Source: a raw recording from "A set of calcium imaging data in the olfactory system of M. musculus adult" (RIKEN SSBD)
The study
The collection holds in vivo two-photon GCaMP recordings from the olfactory system of living adult mice (sensory neuron cell bodies, their axon terminals in the olfactory bulb, and mitral/tufted cells). It was made to compare activity during nasal airflow and during odors at several dilutions.

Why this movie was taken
It is trial 3 at airflow rate 200 (probably mL/min) in field posterior3, one of repeated trials at rates including 50, 100, 200 and 300. GCaMP (variant not recorded) is in olfactory sensory neuron axon terminals in glomeruli. Both panels show the same 509 x 509 µm field, 1.99 µm per pixel. Left: fluorescence in gray, lightly smoothed. Right: dF/F against the mean of 0-9 s, with 4 µm blur: black no change, red +12%, yellow +32%, white +60% or more, blue -10%, cyan -20%. There are 104 frames, 0.429 s apart, each a 3-frame running mean, covering 0.0-44.2 s. Stimulus times are not recorded; an onset near 13 s is only inferred from sampled trials of the series. Motion, bleaching and detector offset are uncorrected. Single sniffs cannot be resolved, and fast flicker or banding may be aliasing.

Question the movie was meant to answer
Does airflow through the nose, at this rate, change calcium in sensory neuron terminals, and if so when and in which glomeruli?

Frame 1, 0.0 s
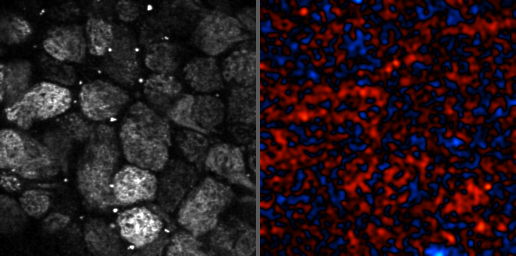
The sensory axons are near rest, with no glomerulus clearly active. Each rounded, textured patch is a glomerulus, roughly 50-130 µm across (an elongated one in the lower centre reaches about 180 µm), where GCaMP-filled terminals of olfactory sensory neurons intertwine. Dark gaps between them probably hold unlabelled periglomerular cells and vessels. From other work, axons converging on one glomerulus come from neurons expressing the same odorant receptor, so each patch reads out one receptor type. Spikes from the nose open calcium channels in the terminals, triggering glutamate release onto mitral, tufted and periglomerular cells; GCaMP reports that calcium, smoothed over many spikes.

The trial asks whether moving air alone can drive these inputs. In other studies many sensory neurons respond to pressure, apparently through the cAMP cascade that also carries odor signals, and airflow evokes sensory input in about half of glomeruli (PMC13116878). Trace odorants in the air could also excite them.

Glomeruli already differ greatly in resting fluorescence, which may reflect indicator expression, axon density, depth or resting calcium, so brightness alone does not identify active ones. The dF/F map shows a weak excess averaging about 1% over the field, mixed with small falls and mostly ignoring glomerular borders. Such a shared excess, including an area toward the lower right, could reflect breathing-linked activity, early bleaching or small movement.

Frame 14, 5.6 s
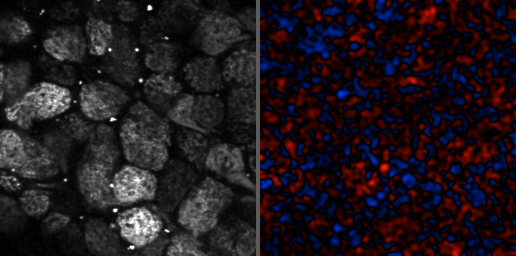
The sensory terminals stay at rest, and no glomerulus switches on as a unit. The weak excess of the first second, including the lower-right patch, fades by about 2 s. Fluorescence then dips slightly across the centre and lower field before returning to a balanced mix by 5.6 s. Because this dip and recovery cross glomerular borders, a shared influence such as breathing-linked input, slight tissue movement or laser settling is more likely than one receptor type firing. The partial rebound also argues against steady bleaching alone.

A small spot between the large central glomerulus and the bright one below it lasts from 4.7 to 5.6 s, but its position at a border suggests slight movement.

Quiet terminals need not mean silent axons. From other work, sensory neurons fire spontaneously at low rates, partly from basal receptor activity. Thousands of unsynchronized axons per glomerulus would probably average to steady calcium, the background against which an airflow response must stand out.

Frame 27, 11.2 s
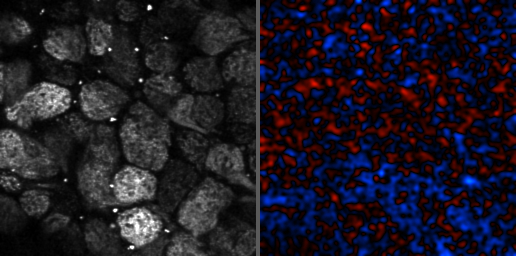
The sensory terminals are still at rest, with no glomerulus brightening as a unit. Calcium signal instead wavers weakly across many receptor types together: it dips by about 1% over much of the field near 7.3 s, most clearly in the upper and middle parts, and is back to a balanced mix by about 9 s. By 11.2 s the lower third sits slightly below baseline while a band across the middle is slightly above it, and the boundary cuts through individual glomeruli.

Axons sharing a receptor should rise or fall across their whole glomerulus, so this pattern argues against receptor-specific input. It could be breathing-linked input or tissue movement caught at different phases as the scan crosses the field, an aliasing effect. The recovery after 7.3 s again counts against simple bleaching.

The earlier border spot is gone by about 6 s, so it was not sustained activity. Averaged over a glomerulus, the resting wavering stays within about ±5%, so an airflow response would need to exceed that and follow glomerular outlines.

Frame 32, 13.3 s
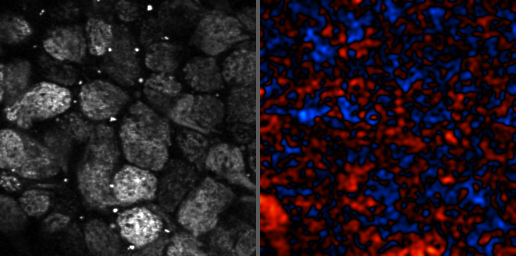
Sensory axons now begin to drive a first glomerulus, and calcium rises across it as a unit. The dim glomerulus at the lower left edge is unremarkable at 12.9 s, but at 13.3 s its visible area averages about 10% above baseline, well beyond its resting wavering of about 1-2%. Unlike the earlier wavering, this rise is compact and roughly follows a glomerular outline, as expected if many axons sharing one receptor fire together. Its dim resting signal shows that brightness did not predict responsiveness.

A patchier rise of about 9% appears at the bottom edge, and the elongated glomerulus beside the bright central-lower one gains only about 2%; these are still tentative. The timing fits the inferred airflow onset near 13 s, though frame averaging blurs it by about 0.4 s, and a top-to-bottom scan could make lower glomeruli seem to lead. Pressure or trace odorants could both be responsible.

The bright glomerulus at the left gains signal along its upper edge and loses it along its lower edge from about 12 s, suggesting slight tissue movement rather than calcium change.

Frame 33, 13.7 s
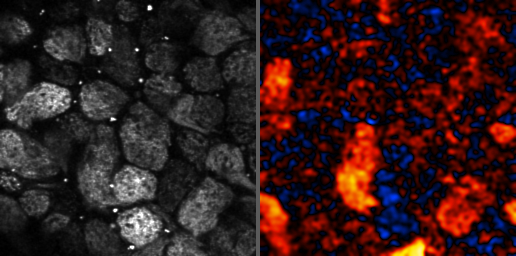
Sensory axons of several receptor types are now driving their glomeruli almost together, which confirms the two tentative sites at 13.3 s. Calcium in the elongated glomerulus climbs from a trace to about 17% above baseline (20% in its lower half) and stops sharply at its bright neighbour. The bottom-edge site jumps to about 35%, and the lower left one keeps climbing to about 16%. The dim glomerulus at the left edge and small areas at the right edge join at about 15%, while the large lower-right glomerulus rises more weakly.

Such abrupt, border-respecting rises fit a shared stimulus recruiting many axons per glomerulus; tissue movement would not fill whole outlines. The response is selective: the two bright central-lower glomeruli stay at or slightly below baseline, and much of the upper field barely changes. Receptor types therefore probably differ in sensitivity to airflow or to trace odorants it carries. The small dip, about -2%, is still within the resting wavering; it could be noise, movement or, more speculatively, presynaptic inhibition.

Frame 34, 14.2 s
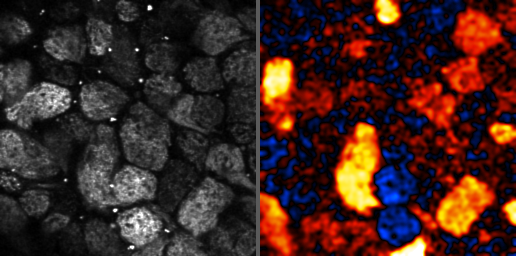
Airflow-locked input now reaches further receptor types, and some terminals lose calcium while others gain it. The bottom-edge glomerulus leads at nearly 60% above baseline, with the left-edge, elongated and lower-right ones at about 45%, 35% and 23%. In the upper field, a small top-edge glomerulus, faint at 13.7 s, is now strong, and several toward the right fill in at about 10-15%. The upper field was therefore late or weak rather than unresponsive. Scan order cannot explain all of this: the left-edge glomerulus leads right-hand ones at similar height, so receptor types probably differ in sensitivity or latency. The three-frame averaging stretches every rise, so the true onsets may be sharper.

The dip in the two bright central-lower glomeruli grows to about -5% and now fills both outlines, which makes slight movement a poorer explanation. Their axons may be firing less, perhaps through inhibition at the receptors themselves, or local interneurons may be releasing GABA or dopamine onto their terminals. In other work such GABA-B inhibition acts largely within one glomerulus (PMC7335155), so active neighbours are a less likely source. This movie cannot separate these.

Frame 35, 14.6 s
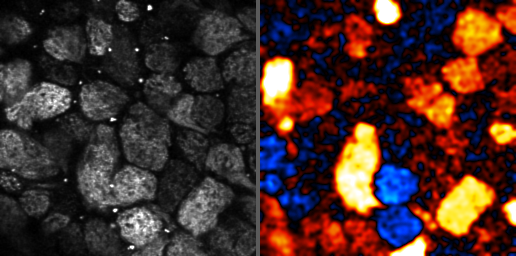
Airflow-driven input keeps building in most recruited glomeruli, but the first one to respond is already losing calcium. The left-edge and small top-edge glomeruli reach the top of the scale (60% or more), the elongated one climbs to roughly 50%, the lower-right one to about 40%, and the upper-right group to about 20-25%. The lower left glomerulus instead falls from about 20% to 8%. Because its neighbours are still rising, a field-wide change in light or focus is unlikely. Its axons may adapt faster, receive presynaptic inhibition, or follow individual breaths; one falling frame cannot decide.

Suppression also deepens, to about -11% in the upper of the two bright central-lower glomeruli and -7% in the lower one, and faintly appears in small lower-left glomeruli and part of the large left one. Reduced firing or local inhibition both remain plausible. The larger dip following two outlines strengthens the case for a real calcium decrease there, while the patchier left-side dips could still include movement.

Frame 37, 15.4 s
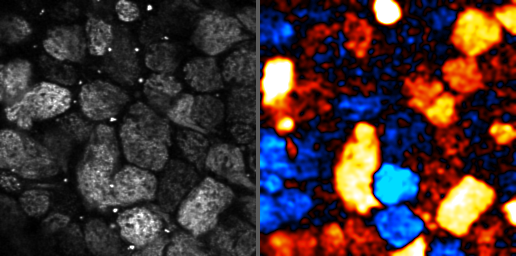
Excitation is levelling off in most strongly driven glomeruli, while calcium loss deepens and spreads. The elongated glomerulus peaks near 50% and eases to about 46%, the lower-right one edges up to about 49%, and the small right-edge and bottom-edge ones already slip back. The upper-right corner glomerulus is slower: it was barely raised a second ago and has now reached about 34%. Meanwhile the upper bright central-lower glomerulus falls evenly to about -20%, the end of the scale, and its partner reaches about -12%.

The first responder at the lower left has swung from about +20% to -11% across much of its area in just over a second. Adaptation alone should return terminals toward baseline, so this undershoot suggests loss of ongoing calcium entry, through less spontaneous or breathing-driven firing or through presynaptic inhibition. It also supports the idea that resting axons were not silent.

Broader dips in the large left glomerulus and its small neighbours make movement less likely there. Fainter, patchy losses near the centre remain tentative.

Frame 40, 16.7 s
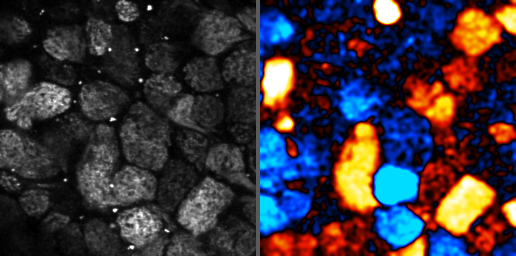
Calcium loss now spreads to more receptor types, while excitation begins to ebb in several recruited ones. The glomerulus just above the elongated one goes from a dip across its lower half to a loss across most of its outline, about -12%, and a small one at the upper-left corner reaches about -18%. The large central glomerulus falls more weakly, to about -5%, but also out to its border, so the central losses I called tentative now look real. The lower of the bright pair and the first responder at the lower left reach roughly -17 to -19%.

These declines build over seconds, whereas most excitation rose within one or two. Gradual clearing of resting calcium, slow GCaMP decay or growing presynaptic inhibition could each explain that. Inhibition that simply spreads to neighbours fits poorly, because the dim glomerulus beside the strongly active lower-right one stays slightly raised, though stray light may contribute.

The elongated, lower-right and upper-right glomeruli slip back modestly and the bottom-edge one steeply, to about 35%, probably through adaptation, while the upper-right corner one still climbs. Faint rises at the upper left fade.

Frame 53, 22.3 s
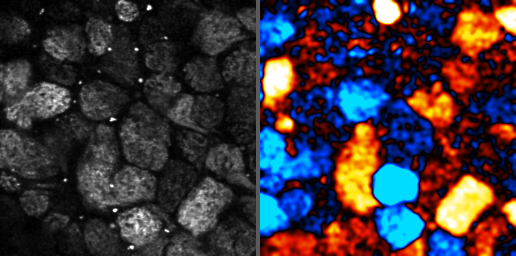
Sensory input has settled into a sustained phase: the same receptor types stay excited or suppressed for over five seconds, but each drifts at its own rate. The elongated glomerulus slips from roughly 38% to 30% above baseline and the bottom-edge one from 35% to below 20%, while the lower-right one holds near 45% and the large upper-right one near 23%. The upper-right corner glomerulus instead climbs on, from about 37% to 50%. Left-edge and top-edge terminals remain at the top of the scale, which hides part of a decline: the left-edge excess in raw fluorescence shrinks by about a fifth. These differences probably reflect receptor-specific adaptation, slow recruitment or terminal inhibition rather than a uniform loss of airflow.

Calcium loss deepens as some excitation fades. The glomerulus above the elongated one drops gradually to about -18%, and the lower bright one reaches a similar level, while the large central one stays only weakly reduced. Such a slow decline makes GCaMP decay alone, which I offered at 16.7 s, less likely; progressively reduced axon firing or sustained presynaptic inhibition fits better. Bleaching may contribute, but cannot easily explain this selectivity.

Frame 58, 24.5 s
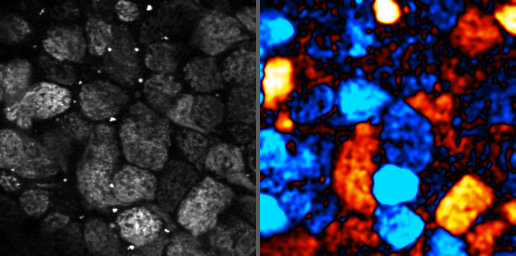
Excitation now starts to collapse in most recruited glomeruli at once, probably because the airflow has stopped. Through 23.2 s their terminals hold nearly steady. Calcium then falls in step from about 23.6 s: the elongated glomerulus drops from about 31% to 17% above baseline, the lower-right one from 48% to 27%, and the upper-right group to about 5-12%. The left-edge one slips from the top of the scale, while the top-edge one stays at it although its raw signal is already falling. Earlier, each receptor type drifted at its own rate, so this shared timing favours loss of the common drive over adaptation. Clearance of calcium and GCaMP decay would stretch the fall.

Suppression does not lift with it. The glomerulus above the elongated one and the large central one deepen slightly, and a small upper-field glomerulus that rose weakly at airflow onset swings to about -13%. If interneurons driven by sensory input impose this inhibition, it must outlast that input; alternatively, sensory axons may stay less active after airflow. A small field-wide dimming could add to these losses, but the lower bright glomerulus barely changes.

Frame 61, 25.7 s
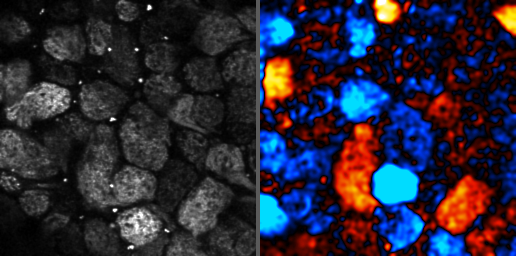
Sensory terminals of both kinds now move back toward baseline, as expected if the shared airflow drive has ended. The large upper-right glomerulus falls from about 11% to nearly baseline by 25.3 s, the lower-right one from about 27% to 16%, and the left-edge and top-edge ones drop well below the top of the scale. The elongated glomerulus instead pauses at about 15-16%. Indicator decay alone fits poorly with that pause; its axons may still be firing, or release from presynaptic inhibition may be offsetting the loss of drive.

Suppression is also starting to lift, one to two seconds after excitation began to fall. The lower bright glomerulus recovers from about -18% to -9%, and the one above the elongated glomerulus and the large left one lighten slightly. Opposite changes argue against field-wide dimming or bleaching. The upper bright and lower left glomeruli stay at the scale limit, but their raw fluorescence has begun to rise, so recovery there is hidden rather than absent. Fading inhibition or returning spontaneous firing could both explain the rebound.

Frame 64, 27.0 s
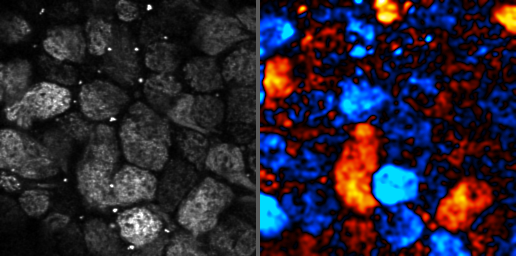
Suppressed terminals keep regaining calcium, while excited ones split into those still decaying and those holding an after-response. The glomerulus above the elongated one recovers from about -17% to -13%, the large central one moves closer to baseline, and the large left one fills in from about -9% to -4%. The upper bright glomerulus finally comes just off the scale limit, and its raw fluorescence shows that it had been recovering for more than a second. The lower left one still sits at the limit.

Left-edge terminals meanwhile drop from roughly 30% to 20%, and the top-edge ones fall further. The lower-right glomerulus stops falling near 16%, and the elongated one edges up from about 15% to 18%. A plateau some three seconds after the decline began argues further against GCaMP decay alone: those axons probably keep firing, driven by lingering odorant, slow receptor shut-off or ordinary breathing, or their terminals are being released from presynaptic inhibition. Because left-edge calcium falls as suppressed sites rise, uniform drift in brightness cannot explain both.

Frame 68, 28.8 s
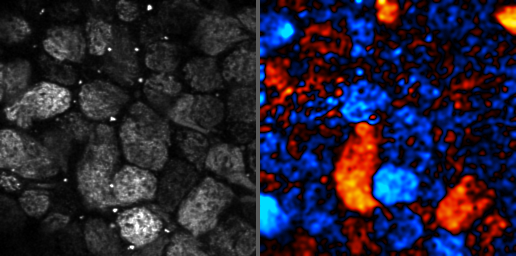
The upper bright glomerulus now clearly regains calcium, while excited receptor types separate further into fast and slow decayers. Its signal lifts from the scale limit to about -15% across the outline, with the right side leading. This gradual recovery, spread over several seconds after excitation began to fall, fits slowly returning spontaneous firing or fading presynaptic inhibition. The glomerulus above the elongated one also recovers, to roughly -10%, while the lower left one stays mostly at the limit.

Left-edge terminals fall from about 20% to 8%, and the top-edge ones drop to below 20%. The elongated glomerulus stays level at about 18%, whereas the lower-right one loses about a third of its signal, from 16% to 11%, with its right flank fading most visibly. The upper-right corner glomerulus still holds above 20%. Terminals with the same indicator should clear similarly, so continued firing in selected axons remains the better explanation for the plateau.

The large central glomerulus shifts only within its resting wavering, and a faint patch beside the lower-right glomerulus remains tentative.

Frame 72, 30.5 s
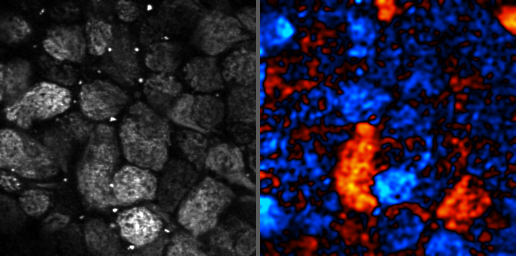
Calcium continues to recover in suppressed terminals, and the first responder at the lower left finally joins them visibly. Much of its area lifts off the scale limit to about -15%, while the upper bright glomerulus becomes a patchier -13% and the one above the elongated glomerulus eases to about -9%. Their staggered recoveries suggest that spontaneous firing returns, or presynaptic inhibition fades, at different rates for different receptor types.

The after-response has now become uneven. The elongated glomerulus holds at about 17% and the lower-right one settles near 10-11%, while the upper-right corner one falls to about 15% and the top-edge one to 14%. Left-edge terminals are almost at rest, near 4%. Selected axons therefore probably still fire, each with its own waning drive.

A small glomerulus up and to the right of the large central one shows a weak dip of about -3 to -4%. This lies within the resting wavering, and the surrounding upper field also darkens slightly, so a receptor-specific loss there is doubtful.

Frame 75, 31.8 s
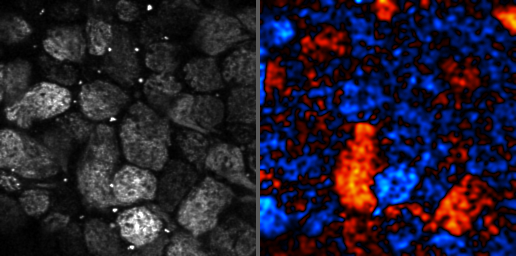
Calcium keeps returning to suppressed terminals, and one receptor type in the upper left shows a weak late rise. The upper bright glomerulus lifts to about -10%, the one above the elongated glomerulus to about -5%, and the lower bright one to a patchy trace. The first responder at the lower left also eases to roughly -12%. Returning spontaneous firing or fading presynaptic inhibition both still fit.

The upper-left glomerulus goes from scattered specks to about 5% on average over four frames, barely above its resting wavering. Its axons may be rebounding from reduced input or following breathing, but because several areas drift upward together, shared wavering probably contributes and the rise is tentative.

The elongated glomerulus holds at about 16-17%, the lower-right one is level near 10%, and the upper-right corner one stays near 15%, so their axons probably still fire.

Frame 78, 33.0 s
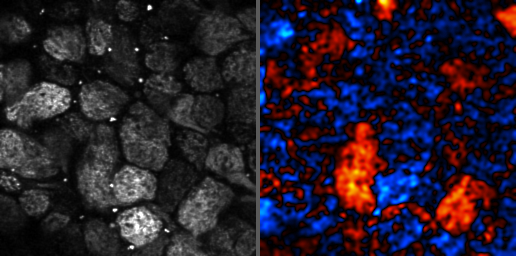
Sensory input is mostly in a slow tail, with one strongly driven receptor type nearly at rest while others keep an after-response. Left-edge terminals, among the most strongly excited during airflow, stay within about 5% of baseline and are now hard to distinguish from background flicker. The elongated glomerulus still holds near 16%, weaker at its narrow top but with no decline in its lower part, and the lower-right, upper-right corner and top-edge ones stay near 11-13%. Roughly nine seconds after excitation began to fall, this contrast favours selective residual firing over shared indicator decay.

Suppression eases unevenly: the glomerulus above the elongated one becomes patchy near -4%, the lower left one about -10%, and the upper bright one about -8%. Returning spontaneous firing or fading presynaptic inhibition still fits.

The upper-left rise stops growing at about 5% and loosens its outline, so a true rebound looks less likely. A lasting raised rim between the bright pair probably reflects slight tissue displacement rather than axon activity.

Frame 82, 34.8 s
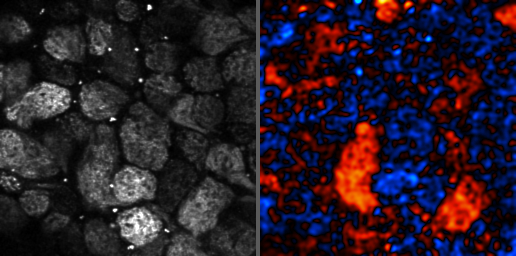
Sensory input stays in its slow tail, with an after-response in several receptor types more than ten seconds after excitation began to fall. Calcium in the elongated glomerulus evens out: its hottest spots in the lower half fade while its narrow top regains a little, leaving it near 15% overall. The lower-right, upper-right corner and top-edge glomeruli hold at about 12%. Lasting, whole-outline signal still favours residual axon firing over slow indicator decay, but a slow shift in focus or resting brightness is harder to exclude as it persists.

Suppression keeps easing, to about -6% in the upper bright glomerulus and the upper-left corner one, and to a patchy -4% at the lower left. The large central glomerulus remains only about 3% below baseline, too little to separate from shared wavering.

The raised rim between the bright pair breaks up, while a strip strengthens along the upper edge of the bright left glomerulus. Both lie at borders and suggest tissue movement. A small rise at the left edge nearby is therefore tentative.

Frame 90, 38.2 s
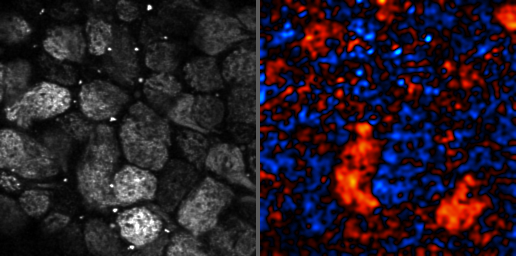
Sensory input remains in its tail, and the after-response in the elongated glomerulus weakens. Its calcium holds near 16% to about 36.5 s, then drops to about 11% and becomes patchier, so it loses about a third of the remaining signal within two seconds. The lower-right glomerulus stays near 11% and the upper-right corner one near 13%, while top-edge terminals fade to about 6%. Unequal decay still favours selective residual firing.

Suppressed terminals have not returned steadily to rest. The upper bright glomerulus recovers to about -3% by 36.5 s, then sits near -5%, and the small upper-left corner one reaches baseline before slipping to about -5%. Much of the field brightens by about 1% and dims again over the same two seconds. This shared rise and fall across excited and suppressed receptor types resembles the earlier baseline wavering, so breathing-linked input, movement or focus explains it better than renewed inhibition, and it may exaggerate the drop in the elongated glomerulus. A brief patch above the lower-right glomerulus follows the same timing. The upper-left rise reaches about 8% and is falling again, so a rebound remains doubtful.

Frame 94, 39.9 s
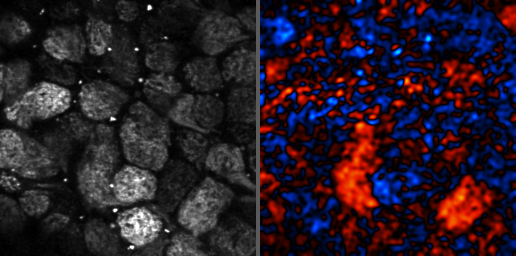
Sensory input stays in its tail, while a weak wavering shared across receptor types dominates the change. Over much of the upper field calcium signal slips just below baseline by about 39.1-39.5 s, including in the large upper-right glomerulus; the middle and lower field then drifts upward. The large central glomerulus goes from about -3% to baseline, so its weak deficit is not fixed. Opposite drifts in neighbouring bands resemble the pre-airflow pattern, so breathing-linked input, movement or focus explains them better than new receptor-specific signalling.

The upper-left rise disappears within about a second, so a late rebound there is unlikely. One glomerulus toward the upper right stands out at about 5% because its surroundings darken, not because it gains signal.

The elongated glomerulus stays at its lower level, about 12%, and the lower-right one, also about 12%, fills out along its right flank, probably residual firing plus the shared drift. The upper-right corner falls to about 8%, and top-edge terminals stay near 5%. The upper bright glomerulus stays weakly reduced, about -4%, so its axons or terminals have not fully recovered.

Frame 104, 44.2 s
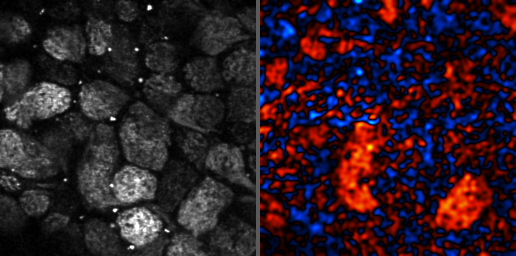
Most sensory terminals end the trial near rest, but two receptor types still carry a clear after-response about 20 s after excitation began to fall. The elongated glomerulus stays near 12%, patchier in its lower part, and the lower-right one near 13%. The upper-right corner glomerulus has dropped to about 5-7%, and small end rises at the top and left edges occur as much of the field drifts up. Residual firing remains my preferred explanation for the lasting pair, although a slow shift in focus or resting brightness becomes harder to rule out without a return to baseline. Fine paired streaks in the upper left fit a tissue displacement of about half a micrometre.

Suppression is almost gone. The upper bright glomerulus climbs from about -4% to a mix of small rises and falls by 44.2 s, so its calcium is close to baseline, while the small upper-left corner one remains near -6%. Returning spontaneous firing or fading presynaptic inhibition both still fit.

The upper-left glomerulus brightens again from about 42.5 s, but only to about 4%, within its resting wavering.

Overall, this trial supports selective excitation and suppression locked to a stimulus from about 13 s, probably airflow, though trace odorants remain possible.

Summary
Sensory axons sharing a receptor type converge on one glomerulus, where GCaMP reports the terminal calcium entry that drives glutamate release. From 0 to about 13 s these inputs stayed near rest, with wavering of a few percent that ignored glomerular borders. A lower left glomerulus rose at 13.3 s, and several others within a second. By 15 s the left-edge, top-edge and bottom-edge glomeruli reached about 60% or more above baseline, and the elongated and lower-right ones nearly 50%. Other terminals lost calcium over seconds, most strongly the upper of the bright central-lower pair, to -20% or beyond. The first responder swung from about +20% to -11% by 15.4 s, while an upper-right corner glomerulus climbed slowly to 50% by 22.3 s. Both patterns lasted until about 23.6 s, when excitation fell together, probably because airflow stopped. Suppressed terminals began recovering one to two seconds later and were mostly near baseline by 44.2 s. The elongated and lower-right glomeruli remained about 12% raised. Changed axon firing and presynaptic inhibition could both shape these signals.

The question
Partly answered. Terminal calcium clearly changes, in both directions and in whole glomeruli, from 13.3 s until a shared decline near 23.6 s. The frames at 14.2 and 24.5 s show it best: left-edge, top-edge, elongated, lower-right and upper-right glomeruli are excited, whereas the bright central-lower pair and, by 24.5 s, the one above the elongated glomerulus and several left-side ones are suppressed. The frame at 0.0 s lacks this pattern. Two other trials at this rate in the same field repeat the onset, the early reversal at the lower left, the suppression and the decline near 24 s, so the pattern is locked to the stimulus. In one trial at rate 50, excitation is weaker and mostly gone by about 19 s, and the lower left glomerulus stays excited instead of reversing, so the response probably depends on rate.

The movie cannot show that airflow itself is the cause: stimulus times are only inferred, no trial without flow was compared, and trace odorants or altered breathing remain possible. Frame averaging blurs onsets, and the color limits and uncorrected offset make amplitudes approximate.

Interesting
1. Suppression is widespread and slow, so airflow may reduce ongoing axon firing or engage presynaptic inhibition. I am confident of the calcium loss, not the mechanism. Inhibition from excited neighbours fits poorly: GABA-B inhibition of these terminals acts largely within one glomerulus in other work (PMC7335155), and at rate 50 the upper bright glomerulus stays suppressed after its visible neighbours have lost their excitation. Imaging the sensory neuron cell bodies, and blocking GABA-B and D2 receptors in the bulb, would separate reduced firing from terminal inhibition.

2. Receptor types follow different time courses. The first responder reverses within about two seconds, whereas the upper-right corner glomerulus, at about 6% at 14.2 s, peaks near 22 s and is still near 15% at 31.8 s. Adaptation, inhibition or slow odorant arrival could explain this. I am fairly sure of the contrast, which recurs in the two other trials, though the field edge cuts off both glomeruli. Trials with recorded flow and filtered air would test it.

3. The elongated and lower-right glomeruli stay raised for about 20 s after the decline begins, perhaps through residual firing. The same two stay 12-18% raised in the other trials at this rate but not at rate 50, which argues against random focus drift; I am moderately sure, since a stimulus-locked tissue shift is possible. Longer recordings with no-flow controls, motion correction and a calcium-insensitive reference would help.

